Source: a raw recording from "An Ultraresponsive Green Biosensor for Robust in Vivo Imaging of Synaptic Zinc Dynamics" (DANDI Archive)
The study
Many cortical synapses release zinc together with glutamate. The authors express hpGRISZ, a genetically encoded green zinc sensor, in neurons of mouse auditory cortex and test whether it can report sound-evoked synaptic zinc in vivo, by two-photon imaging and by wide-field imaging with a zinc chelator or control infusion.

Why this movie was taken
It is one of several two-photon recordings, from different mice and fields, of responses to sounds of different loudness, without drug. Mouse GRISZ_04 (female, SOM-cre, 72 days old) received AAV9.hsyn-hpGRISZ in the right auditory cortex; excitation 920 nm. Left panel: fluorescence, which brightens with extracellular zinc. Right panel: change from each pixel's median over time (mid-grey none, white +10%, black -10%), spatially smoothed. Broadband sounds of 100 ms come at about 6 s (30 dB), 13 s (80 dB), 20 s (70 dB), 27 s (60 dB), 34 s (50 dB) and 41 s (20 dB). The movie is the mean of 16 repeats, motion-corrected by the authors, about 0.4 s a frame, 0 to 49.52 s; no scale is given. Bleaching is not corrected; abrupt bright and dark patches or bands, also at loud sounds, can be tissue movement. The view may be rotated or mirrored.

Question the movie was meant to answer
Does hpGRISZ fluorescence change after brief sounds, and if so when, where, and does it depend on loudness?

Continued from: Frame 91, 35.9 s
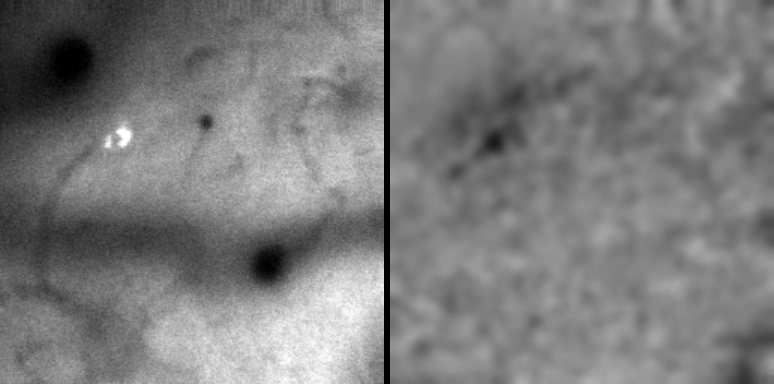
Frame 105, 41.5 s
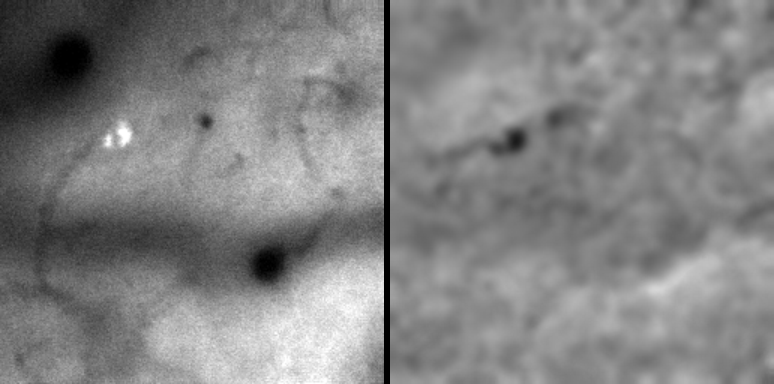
The cortex shows no clear zinc rise at the 20 dB sound, only another displacement, this time opposite in sign to the louder jerks. Just before it, at 40.7 s, nearly all the neuropil lies at its median. From 41.1 s the tissue beyond the broad vessel shadow brightens, and by 41.5 s it has a sharp front along the vessel's edge, while the compact bright structure darkens with a streak. The central neuropil stays slightly below its median, so the brightening is not shared across the cortex, and pooled zinc should not follow a vessel's edge. The onset fits the sound, and the tissue slid the same way after the 30 dB sound, so a small sound-linked movement is possible. A similar excess of about 2% also arose in silence at 36.3–37.5 s, though, so it may equally be spontaneous. Unlike the louder jerks, this shift builds gradually.

In the preceding silence, a deficit appears along that edge at 38.7 s and is gone by 39.5 s. Such deficits are therefore not specific to sound. The dark band near the large round vessel vanishes by 36.7 s, and its margin is pale at 41.5 s; this fast reversal again points to movement.

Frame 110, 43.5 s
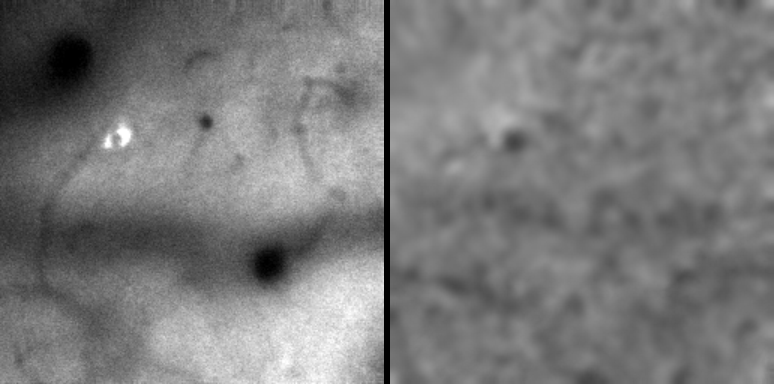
The cortex relaxes from its displacement over the 2 s after the 20 dB sound, and no zinc rise remains in the tissue. The excess beyond the broad vessel shadow keeps its sharp front to 42.3 s, beside a dark streak within the shadow, then fades to a small remnant at 43.1 s and is gone by 43.5 s. Its timing alone could pass for a brief zinc response, but the vessel-shaped border, the paired deficit and the lack of a similar rise after louder sounds favour movement.

The compact bright structure's deficit does not follow this course: it weakens, deepens again at 42.7–43.1 s, then shrinks beside a pale spot. The far corner darkens and recovers too, so the tissue probably shifts in several small steps rather than one. No deep border deficit like those after the louder sounds forms, consistent with a quiet sound failing to trigger that jerk.

The central neuropil stays near its median. By 43.5 s the shadow is faintly dark and a capillary beyond it leaves a dark trace, suggesting a slight remaining offset.

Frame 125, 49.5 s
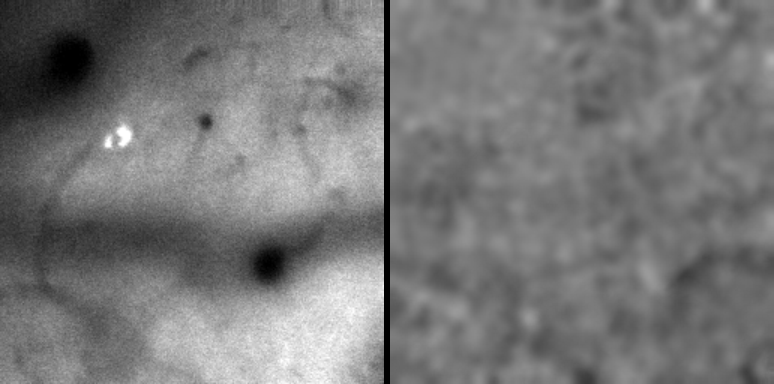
The cortex stays in silence after the last sound and keeps making small shifts, with no late zinc rise. From 44.7 to 47.5 s most neuropil lies within about 1.5% of its median, with thin lines along the vessel's edge, a short-lived border deficit at 47.1 s and a dark streak that comes and goes at the compact bright structure. A broader deficit then builds gradually beyond the vessel border, beside a pale spot, reaches about 3% at 48.7 s, over 7 s after the 20 dB sound, and by 49.5 s has shrunk to a dark rim. Its pattern resembles the shifts after louder sounds but lacks their sudden start, so it is probably spontaneous movement.

The central neuropil shows no shared rise. It ends about 0.7% below its median on average, and the neuropil farther from the vessel sags as much, so a slow decline is present; bleaching or drift in depth could cause it. Across all six loudness levels, the larger changes follow movement, and no brightening of the central neuropil grows with loudness. A response of a percent or so could still be hidden after the loud sounds, where the dimming is larger than that; testing it would need motion controls.

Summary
In zinc-containing cortical synapses, known from other work, ZnT3 loads zinc into glutamate vesicles, and spiking releases both. hpGRISZ across the neuropil should then brighten briefly before zinc is diluted and cleared. In this field, most visible change instead follows displacement of the cortex. In silence, the neuropil beyond the broad vessel shadow rises and falls with a front along the vessel (1.6–4.8 s), and the central neuropil swings by 2% with it. Both rise slowly around the 30 dB sound and stay high to 12.8 s, the centre 1–2.5% above its median. At 80 dB (13.2 s), 70 dB (20.4 s) and 60 dB (27.2–27.6 s) the whole neuropil dims abruptly, by about 1.5–2% in the centre and more beyond the vessel, then recovers within 2–3 s. The border deficit deepens a second time after 80 dB (14.0 s) and slightly after 70 dB (21.2 s). The 50 dB sound brings one shallower jerk (34.3 s), while 20 dB coincides with a gradual local brightening that is gone by 43.5 s. Opposite changes at separate vessels and the bright structure point to movement; the broad vessel shadow barely widens, so dilation is at most a minor cause.

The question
The movie answers only partly. Fluorescence changes after sounds, but I cannot assign any change to zinc. The clearest responses are falls at 13.2, 20.4 and 27.6 s, opposite in sign to zinc release and accompanied by displacement. The suddenness of the jolt grades with loudness: the mean frame-to-frame change is about 5%, 3.6%, 1.9% and 1.3% at 80, 70, 60 and 50 dB, against 0.8% in silence, and no jolt stands out at 30 or 20 dB. This probably reflects movement, known to follow sounds in head-fixed mice and to vary with loudness (PMC9905016), and the loud sounds always come in falling order, so habituation is confounded with level. Averaged over the central neuropil, no brightening grows with loudness. The slow rise at 30 dB starts before the sound. After 50 dB, the cleanest window, any rise is about 0.3% or less, within flicker; in a wide-field recording from the same study the sound-evoked rise is about 0.9%. After the loud sounds a rise of a percent or so could be hidden, so this is no evidence that zinc is not released.

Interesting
1. One spatial pattern carries about 70% of the variance and is much the same in silence and after loud sounds. Loud sounds push it one way, while the tissue slides the other way after the 30 and 20 dB sounds. I am fairly confident this is displacement, largely in depth, less of its cause; quiet sounds might still the mouse. Film the animal and image a zinc-insensitive fluorophore alongside hpGRISZ.

2. The neuropil is about 1.6% brighter through the first 13 s than afterwards, and loses this in one step at the 80 dB sound. The step is too fast for bleaching. The first loud sound may reset the animal's posture, and with it the imaged depth. Compare single repeats, then move the 80 dB sound to other places in the train.

3. The second jerk is clear after 80 dB, slight after 70 dB and absent after 60 and 50 dB. It could be a startle followed by a body adjustment that only the loudest sounds evoke. My confidence is low, as order and level are confounded. Randomise the levels and record body movement.

